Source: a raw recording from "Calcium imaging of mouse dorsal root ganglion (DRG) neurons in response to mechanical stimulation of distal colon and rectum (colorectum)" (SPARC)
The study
The authors record calcium signals from sensory neurons in whole mouse dorsal root ganglia (DRG), ex vivo and still connected to the colorectum, while stimulating the colorectum mechanically and then chemically, to learn which neurons respond and in which ganglia they lie.

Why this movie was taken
One of many recordings across ganglia T12 to S1, not chosen for its content. It shows the S1 DRG of mouse 20200825 (zymosan group; sex and age not given). VGLUT2 neurons express GCaMP6f (brighter when calcium rises); widefield. The stimulus, read from the file name, is probably graded distension (15 to 60 mmHg); onset times are not recorded. "Lyr2" may mean a second focal layer (unsure). Left: fluorescence as deposited, reduced in size. Right: same field, aligned, each spot's rise over baseline relative to its surroundings (black none, white 8%), lightly smoothed; it hides field-wide changes, and movement, focus shifts, debris or dust can light it up. 175 frames, one in 7 of 1225, so brief events may be missed. No time stamps (complete recordings in this series last about 30 to 35 s); scale unknown. Few of a ganglion's neurons serve the colon.

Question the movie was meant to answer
Do any neurons in this ganglion change their calcium signal during the stimulus, and if so which, when and for how long?

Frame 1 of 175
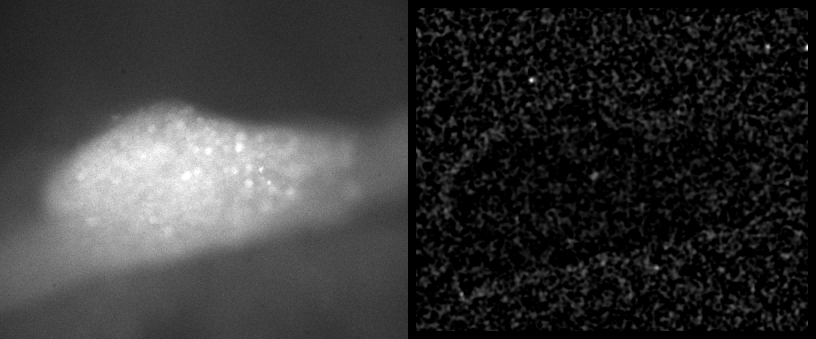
This S1 dorsal root ganglion houses the cell bodies of sensory neurons, whose single axons split to run out to the periphery and into the spinal cord. Some S1 neurons send their peripheral branch through the pelvic nerve to the distal colon and rectum. When the gut wall stretches, mechanically gated channels in those endings depolarise them, and spikes travel toward the cord. Spikes that also invade the soma open voltage-gated calcium channels there, and GCaMP6f brightens; in other work its signal decays over a few hundred milliseconds to seconds, so sustained firing sums to a plateau. The probable graded distension should recruit low-threshold afferents first and high-threshold ones, many of them nociceptors, later.

For now the ganglion looks largely at rest. Packed round somata fill the swelling, which tapers into nerve at both ends, and a group near one taper stands out. That brightness alone may reflect indicator level, depth or resting calcium rather than firing. The change map shows mostly noise over the ganglion; one faint spot coincides with a bright central soma, possibly slightly raised calcium, but a single frame cannot separate this from noise or slight movement. Sharper spots outside the ganglion are not neurons.

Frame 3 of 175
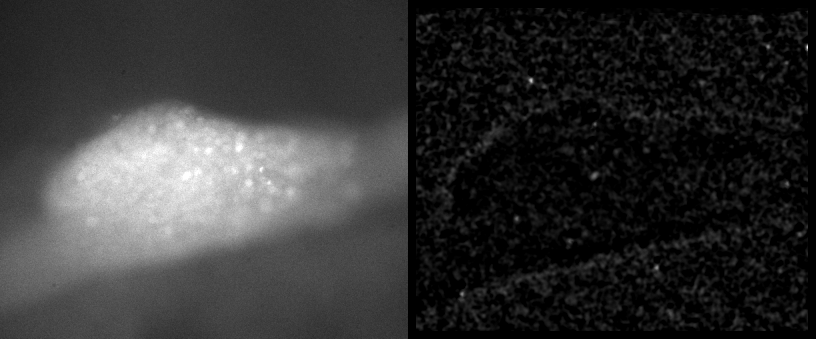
The ganglion stays essentially at rest, with no soma showing a clear new calcium rise and no sign yet of a recruited group of afferents. The bright central soma keeps its faint raised signal across all three samples, roughly 0.4 s if the recording has the usual length, which makes random noise a less likely explanation than I suggested earlier.

If it is calcium, this neuron may be firing at a low rate, or clearing calcium from spikes that came before the recording began. GCaMP6f decay and slow extrusion from a large soma could both hold the signal up this long. Bleaching from a bright start or a small focus offset could look the same, and the ganglion's outline also glows faintly in the change map, as slight movement would produce. A fall later, or a second rise, would help decide.

The few other specks inside the ganglion are too weak to assign to neurons. The quiet fits a gut not yet stretched, or colonic afferents below threshold.

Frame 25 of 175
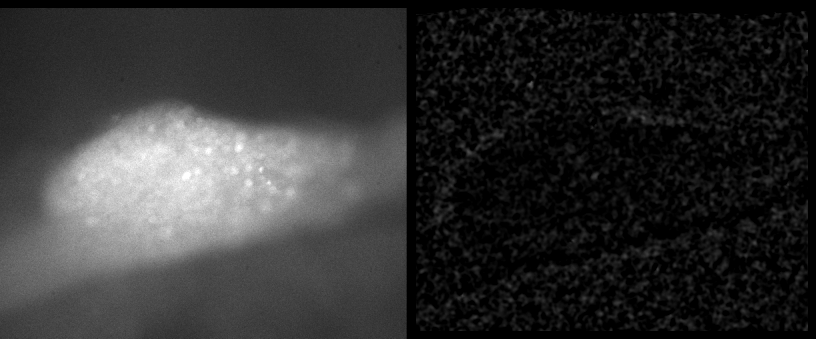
One sensory neuron gives a brief calcium transient as the ganglion makes its first small shift. At about frame 8 the ganglion slides across its long axis. At frame 9 a soma beside the bright group toward the taper, on the lower-border side, rises nearly 3% above its surroundings. It halves by the next sample and is gone by about frame 11, roughly half a second in all. GCaMP6f reports a short burst of spikes with this fast rise and quick decay, and no neighbour or tissue edge lights up with it. In a second recording of this ganglion at another focal layer, the same neuron flashes at the same frame, about twice as strongly. That repeat makes movement or noise unlikely.

The shared timing suggests a programmed event, probably the first distension step. A cell that fires only at onset could be a rapidly adapting afferent, or a mucosal one brushed by inflowing fluid; in this preparation mucosal afferents answer luminal flow rather than distension (PMC6513768). Its class is a guess.

The central soma's faint signal declines smoothly but still stands out slightly. The whole field also loses a few percent, so bleaching explains it best. Pinpoint specks inside and outside the ganglion fade as it shifts, as dust would.

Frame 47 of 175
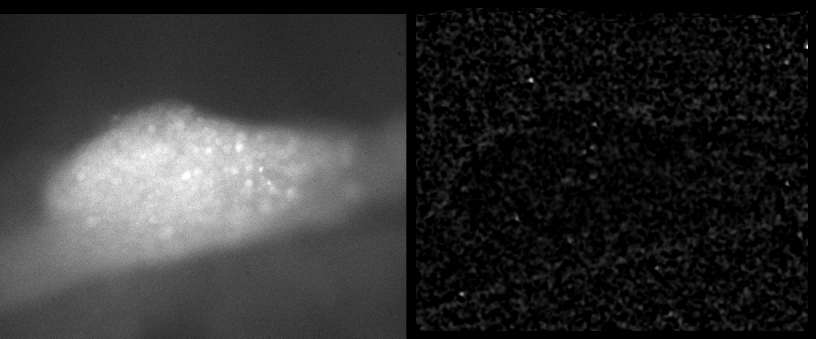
The ganglion shifts again, and this time no sensory neuron visibly answers. It stays still until frame 39, slides further across its long axis within about one sample, and then holds its new position, about 6 s after the first shift at the usual recording length. A second recording of this ganglion makes the same move at the same frame, so drift or chance handling is unlikely. The colorectum is probably being filled to the next pressure and tugging on its nerve.

The neuron that flashed at the first shift stays silent. A cell tuned to the start of filling could behave this way, but so could one whose few spikes fall below detection.

Several pinpoint signals appear from frame 40, some over the ganglion and some well outside it. They are smaller than somata and emerge together with the shift, which fits dark specks of dust crossing the aligned image. The central soma keeps a faint, unsteady trace near noise level with no new burst. If the gut is now more stretched, any afferents responding in this focal plane are too few, too deep or too sparsely active to show, which is plausible when S1 holds only a small share of colorectal afferents (PMC6513768).

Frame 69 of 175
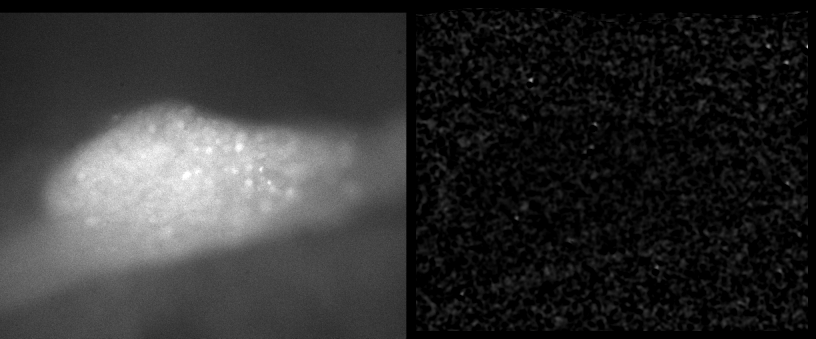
The ganglion is held in its shifted position until about frame 67 and then begins to slide back, while its sensory neurons stay quiet. The hold lasts about 5 s at the usual recording length, the length of each pressure step in earlier work with this preparation (PMC6513768). A second recording of this ganglion is released at the same frames, so the hold probably marks a distension step ending.

No soma shows a rise that clearly lasts. The central soma's weak trace sinks to about noise level during the interval, with no sign of renewed firing. The pinpoint signals stay in place while the ganglion is held and start to weaken together as it is released, both over the ganglion and outside it. Independent neurons would not be expected to do that, which supports dust.

The absence of any plateau argues against strong, sustained firing in the well-focused somata, since GCaMP6f would sum such spikes. It does not rule out sparse spiking, brief bursts between samples, or deeper neurons whose small changes are diluted by out-of-focus glow. The colonic afferents in focus are probably few, or still below threshold.

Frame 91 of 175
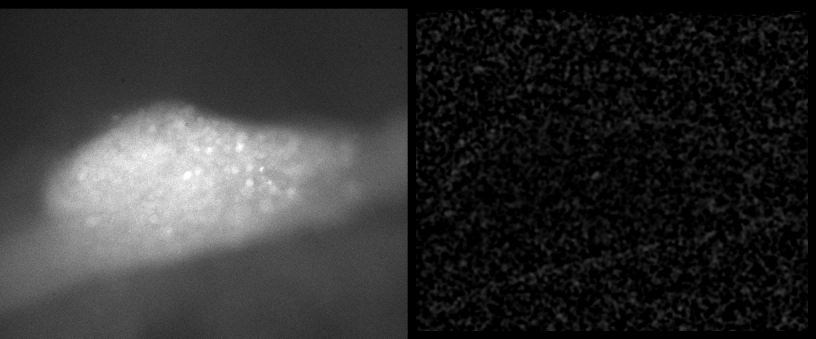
The ganglion creeps back toward its earlier position and then lies still, with at most one brief sign of neuronal activity. At frames 69 and 70 a soma in the swelling brightens by about 2%, then is lost. This could be a short burst as the tension eases, and the same site is active during the earlier hold in a second recording of this ganglion. However, it lasts only two samples and comes while the tissue is moving, so it remains a possible event. No soma builds a lasting rise over the rest of the interval, roughly 4 s at the usual recording length.

A faint trace reappears at the central bright soma in the current frame, barely above the noise. A low-rate discharge would need to persist to be believed. The pinpoint signals have gone by about frame 80, inside and outside the ganglion alike, as the tissue slides back, which strengthens the dust explanation.

The first two shifts came about 33 samples apart, so a further pressure step would be due near frame 73. The ganglion shows no clear jump there. Either that step pulled little on the nerve or the sequence is not that regular. No group of afferents is recruited.

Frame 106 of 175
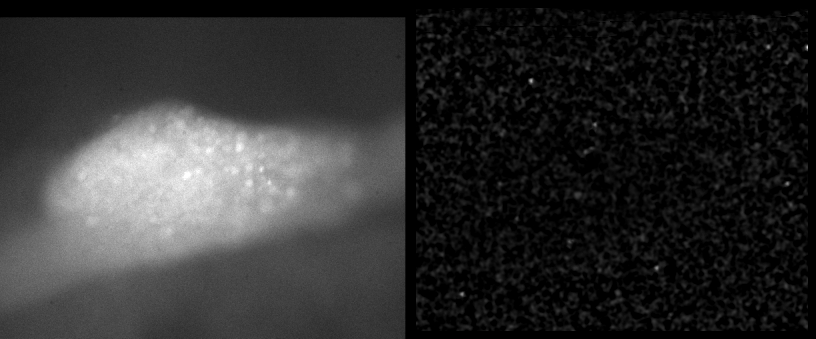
The S1 sensory neurons show no recruitment over roughly 3 s at the usual recording length, until a third sudden displacement begins in the current sample. The ganglion first drifts a little further back from about frame 97, then jumps the other way at frame 106. The central soma's faint return in the last note does not persist, so it gives no support for a low-rate discharge.

Pinpoint signals reappear from about frame 99 to 101 and sharpen by frame 106, several in empty field far from any neuron. They emerge together as the tissue moves, repeating the earlier dust pattern. The few specks over the middle of the ganglion are smaller than somata and appear with that shift, so I would not assign them to neurons.

This jump comes 66 samples after the second one, close to twice the spacing of the first two. A regular series of pressure steps would give that spacing if one step between them moved the ganglion little. The colorectum is therefore probably being filled again and pulling on its nerve, though no pressure trace confirms it. If the wall is being stretched, any afferents responding have not yet loaded their somata with detectable calcium in this focal plane.

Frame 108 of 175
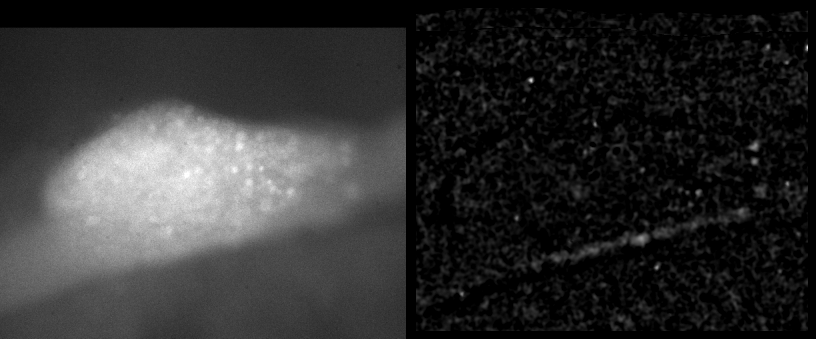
The ganglion is jolted across its long axis by roughly two to three soma widths, the largest shift so far, and I see no clear neuronal recruitment. Within two samples, roughly 0.4 s at the usual recording length, a long band appears along its lower border, where it meets the nerve. The band follows the tissue edge, with a darker strip beside it toward one end, as a shifting or tilting boundary would produce. A volley in GCaMP-bearing axons could also give a linear signal, but it would not be expected to trace the edge this way.

A few spots also rise together among the somata toward the taper, two of them near its far end. Some could be real neurons loading calcium, but nearby somata look crisper as the central one dims, so a focus change is likelier. A rise that outlasts the displacement would favour firing.

A second recording of this ganglion jolts at the same frame. That argues against chance handling and for a programmed event, probably the highest distension step tugging on the nerve. The neuron that flashed at the first small shift does not flash at this one.

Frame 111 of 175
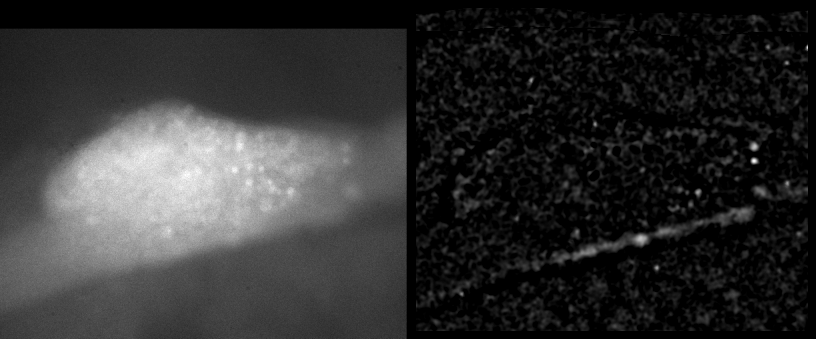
The ganglion goes on tilting or refocusing, and this accounts for most of the change over roughly half a second at the usual recording length. The band along its lower border strengthens steadily, and fainter rims now appear along other edges. Meanwhile several somata in the middle turn into dark holes as the crisp central somata soften. A calcium volley would not be expected to dim neurons and light the tissue outline together.

Two neurons at the far end of the taper give the strongest new soma signals. Both become brighter and more compact over these samples, at positions where round somata are visible in the fluorescence. Calcium entry during firing could climb like this, but somata coming into focus as that end shifts would too, and both rise in step with the band. The small spots among the nearby bright somata hold steady without growing. The displacement has not ended, so the persistence test remains open. Distension pulling on the nerve remains the probable cause of the displacement, though the pressure itself is not recorded.

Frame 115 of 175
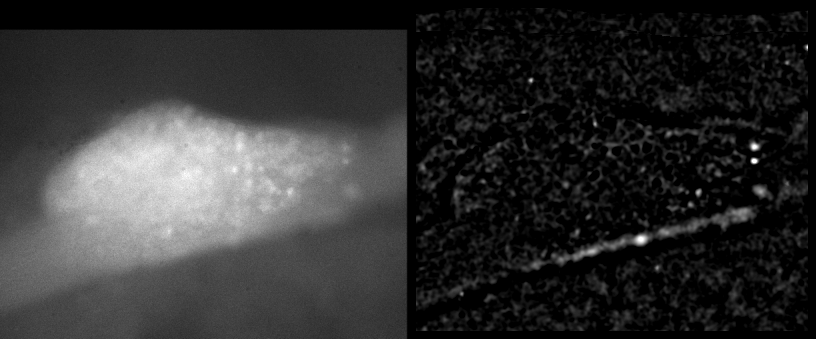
The ganglion keeps tilting or sliding out of focus, now as a slow, smooth drift over roughly 0.7 s at the usual recording length. Toward its upper border, neighbouring somata darken while the narrow gaps between them brighten, forming a mesh. Those gaps hold mainly satellite glia, which should not carry the VGLUT2-driven indicator, so the mesh probably reflects soma light blurring outward rather than calcium entry.

The two neurons at the far end of the taper climb a little further, and a broader patch over another soma beside them also strengthens. Sustained firing could hold calcium high in a few afferents, but their gradual rise keeps pace with the lower-border band and the bright spot on it. GCaMP6f usually climbs faster at the start of a burst, so somata coming into focus at that end remain the likelier explanation. The weaker spots among the nearby bright somata barely change, which shows no spreading recruitment.

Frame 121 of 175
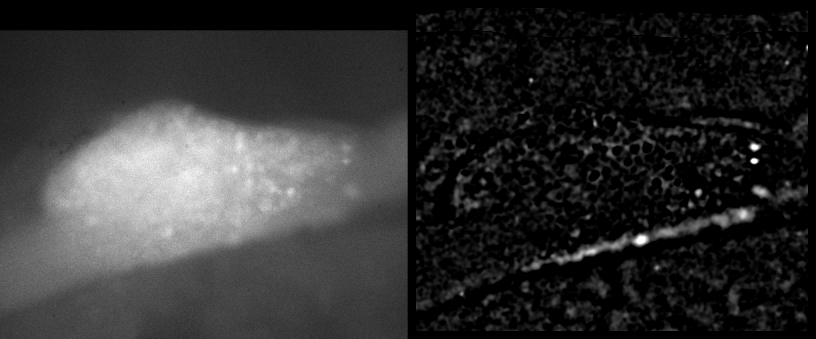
The ganglion continues its slow tilt or refocus for roughly another 1.1 s at the usual recording length, with no sign of new afferents being recruited. More somata in the middle and toward the taper turn into dark holes, and the bright mesh between them spreads. So many neighbours are unlikely to lower their calcium together, so this still reads as soma light blurring outward.

The two neurons at the far end of the taper go on climbing. The change map is near its ceiling over them, but in the fluorescence itself they rise from about 10% to 13 to 16% above their earlier contrast with the surrounding tissue, keeping pace with the bright spot on the border. Sustained firing could add up like this, but it would not be expected to match a tissue edge. The third soma beside them keeps strengthening and becomes more compact and elongated, while the adjacent end of the lower-border band brightens too. That shared, gradual rise favours this end of the ganglion shifting into focus over calcium entry in particular cells.

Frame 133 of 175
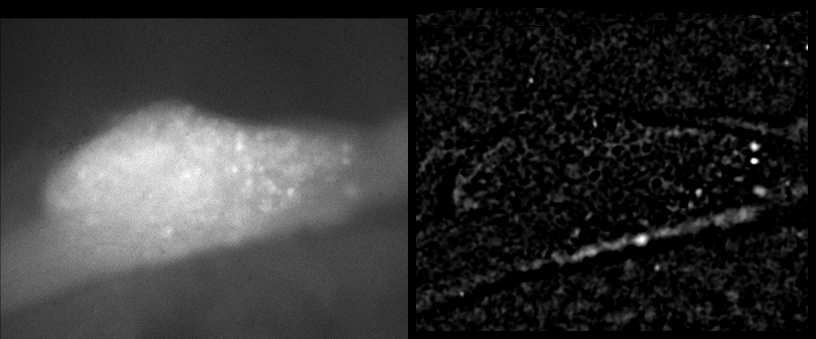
The ganglion is held in its displaced position for roughly 2 s more, still slowly refocusing, and then starts to slide back. Until about frame 131 the far-end somata go on sharpening while the middle of the swelling softens slightly further. Over the next two samples the ganglion slides about half of the way back, the band and mesh weaken, and somata across the swelling look crisper. The whole hold lasts about 5 s at the usual recording length, matching a pressure step, and a second recording of this ganglion is released at nearly the same frames. An emptying gut slackening its pull on the nerve is therefore the probable cause.

The third soma at the far end of the taper dims along with the band. Its two neighbours look almost unchanged in the change map because it was at its ceiling over them. In the fluorescence they have already lost about a quarter to a third of their rise, while the bright spot on the border loses a little more.

That the pair follows the tissue edge points to focus. In the second recording, where these two somata are already sharp before the jolt, they brighten only about a third as much, as refocusing predicts. No other neuron is recruited.

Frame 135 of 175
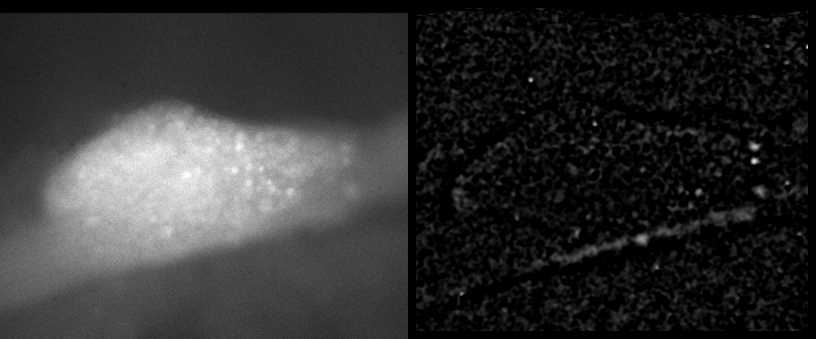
The ganglion is settling back toward its earlier position over roughly 0.4 s at the usual recording length, and the two candidate neurons at the far end of the taper are dimming with it. Their signals, now mostly below the map's ceiling, fall at each sample alongside the lower-border band, the third soma and the spots among the nearby bright somata, while the dark holes and mesh fade too. This parallel return weakens the case for firing: a soma clearing calcium could decay this fast, but would have no reason to track the tissue edge, so loss of focus is likelier.

The two do not fall identically. The upper one softens more, while the lower stays compact and fairly bright. That could be leftover calcium in one neuron, or just different depths in a tilting ganglion. The band has not gone either, so the persistence test is leaning toward movement rather than finished. No other neuron is recruited as the displacement eases, so there is no sign of an off-response.

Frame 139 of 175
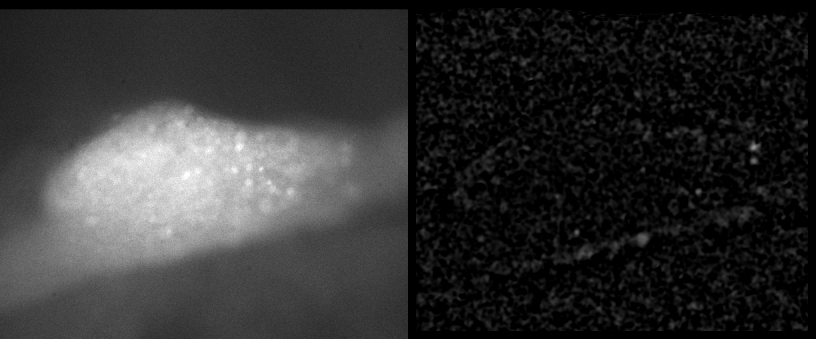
The ganglion keeps relaxing toward its earlier position over roughly 0.7 s at the usual recording length, and both candidate neurons at the far end of the taper go on losing signal. The lower one now drops faster and ends dimmer than its neighbour, so my earlier hint that it might be holding leftover calcium is not supported. The third soma beside them has sunk almost to noise, and the nearby band is now very faint, yet the pair remains visible, as does the compact spot on the lower border. Sharp, bright features register a small remaining focus offset more strongly than diffuse ones, so incomplete return is still likelier than slow calcium clearance.

Away from the edges, deep in the swelling, one small soma brightens by about 2% at frame 137 and fades again within a sample or two. It rises while the border and the far-end pair are falling, so the shared movement does not explain it well. A short burst of spikes as the gut empties is possible, and a repeat would strengthen the case.

The pinpoint signals outside the neurons weaken as the movement subsides, again fitting dust. No group of afferents is recruited.

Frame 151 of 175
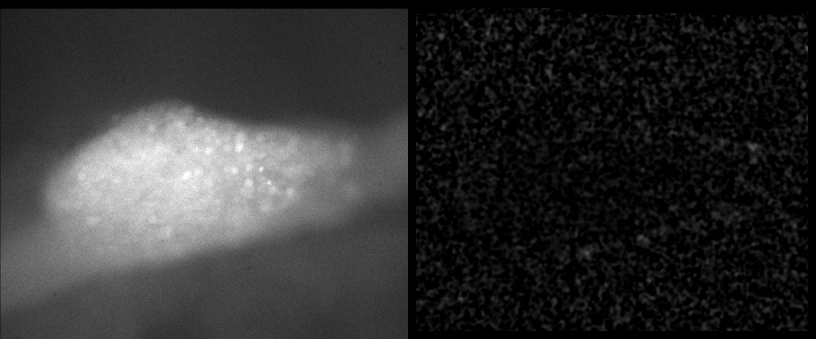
One neuron deep in the swelling probably fires again while the rest of the ganglion finishes relaxing. The small soma that flickered at frame 137 brightens a second time from about frame 142 to 147, by 1 to 2.5% for roughly 1 s at the usual recording length, and then returns to baseline. The ganglion has almost stopped sliding by then, and the border is fading, so movement is a poor explanation. The same site brightens in a second recording of this ganglion, though at another time, which favours a real but irregularly active cell over an off-response tied to the gut emptying. A second soma further into the swelling may brighten briefly near frame 145, too weakly to count.

The two neurons at the far end of the taper lose most of their remaining signal. Their quick drop has become a slow tail, with the lower neuron near noise level by frames 147 to 149 and the upper one keeping a weak trace. The lower-border band fades over the same period. Calcium leaving a soma could fade in two phases like this, but the border shares the time course, so stretched nerve and connective tissue creeping back explain both more simply. The persistence test ends without support for firing in the pair.

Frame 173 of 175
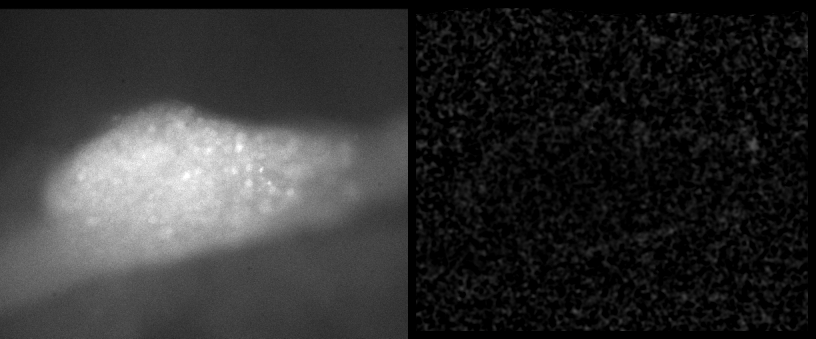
The ganglion lies still, and its sensory neurons stay at rest for roughly the last 4 s at the usual recording length. It is back where it lay before the large jolt, yet the far end of the taper and the lower border stay slightly crisper than before, so the remaining difference is probably one of depth. The upper candidate neuron there keeps a weak trace that flickers without fading, about 3% above its earlier contrast in the fluorescence, and its lower neighbour keeps about 2%. I described this as a slow tail, but it has levelled off. Calcium left from firing should keep falling as pumps clear it, whereas a small lasting focus offset would hold steady. Low-rate firing in the upper neuron is possible but not shown.

No other soma rises, and the neuron in the swelling that flickered during the release stays quiet. Across the recording, then, the far-end pair gives no response separable from movement. The cell that flashed at the first shift remains the one clear calcium response, with the swelling neuron as a probable second. Other colonic afferents here may be out of focus, below threshold or firing too sparsely.

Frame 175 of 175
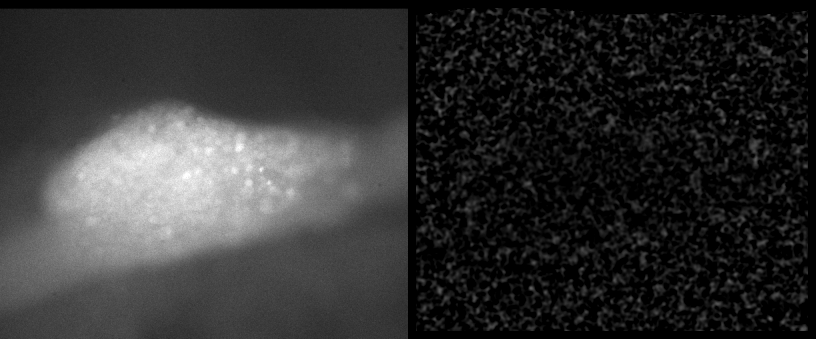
The ganglion's sensory neurons end the recording at rest, with no new calcium rise over the last 0.4 s or so at the usual recording length. In the change map the upper candidate neuron at the far end of the taper and the faint line along the lower border are almost lost in the final sample, but noise rises across the whole field there, probably because smoothing has fewer images to draw on at the end. In the fluorescence itself the upper neuron keeps its small excess unchanged. So neither calcium clearance from that neuron nor a completed return of the ganglion is shown, and a small lasting focus offset remains the likelier source of both traces.

The answer is narrow: one neuron fired briefly at the first shift, one in the swelling probably fired while the last displacement was released, and no other soma in this focal plane shows a response clearly separable from the ganglion's movements. Sparse firing, brief bursts between samples or deeper colonic afferents could still have gone undetected.

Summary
Sensory neurons in the S1 ganglion send single, branching axons to the periphery and spinal cord, and a few reach the distal colon and rectum. Stretch of the gut wall depolarises their endings, and spikes that invade the soma open calcium channels, which GCaMP6f reports. Times below assume a recording of 30 to 35 s.

The ganglion shifts suddenly at about frames 8, 40 and 106 and slides back from about 67 and 131; the last shift is the largest. A second recording of this ganglion at another focal layer moves at the same frames, so the shifts are probably locked to the distension steps, which last 5 s each in earlier work (PMC6513768). One neuron beside the bright group toward the taper flashed at the first shift. At the largest shift the ganglion moved and refocused: a band lit its lower border, central somata blurred, and two somata at the far end of the taper sharpened. As it returned, a small soma deep in the swelling flickered. No group of afferents was visibly recruited.

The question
Yes, but for few neurons. One soma beside the bright taper group rises nearly 3% at frame 9 and is gone by about frame 11, roughly half a second. The same cell flashes at the same frame, more strongly, in the second recording, so I am fairly confident it is calcium. A soma in the swelling probably fires at frame 137 and again at 142 to 147 (frame 145). A two-sample rise in another swelling soma at frames 69 and 70 is only possible.

The most conspicuous signals, two neurons at the far end of the taper, are probably focus. They rise from frame 107, climb until 131 and fall with the border (frames 111, 131, 135). They change only about a third as much in the second recording, where they are already sharp. Sparse spikes, skipped bursts, deeper neurons and modest responses under the displacement are not excluded, and the pressure itself is not recorded.

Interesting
1. The flashing neuron fires at the first shift and not at the later, larger ones. It may be a mucosal or rapidly adapting afferent answering inflowing fluid rather than wall tension. The transient is fairly sure; the class is a guess. Luminal flow without distension, then slow and fast filling with a pressure record, would decide.

2. The ganglion moves with the probable steps, and its last return is fast, then slow. The distending colorectum may pull on its nerve, and nerve and capsule may relax viscoelastically. The timing is solid; any effect of this tension on the neurons is unknown. Anchoring or cutting the nerve, with a calcium-insensitive red label, would separate strain from calcium entry.

3. The swelling neuron becomes active while the last displacement is released, yet the same site brightens at a different time in the second recording. It may be spontaneously active, perhaps after zymosan, rather than an off-response. Confidence is low. Long recordings without stimulus, compared with saline mice, would test this.

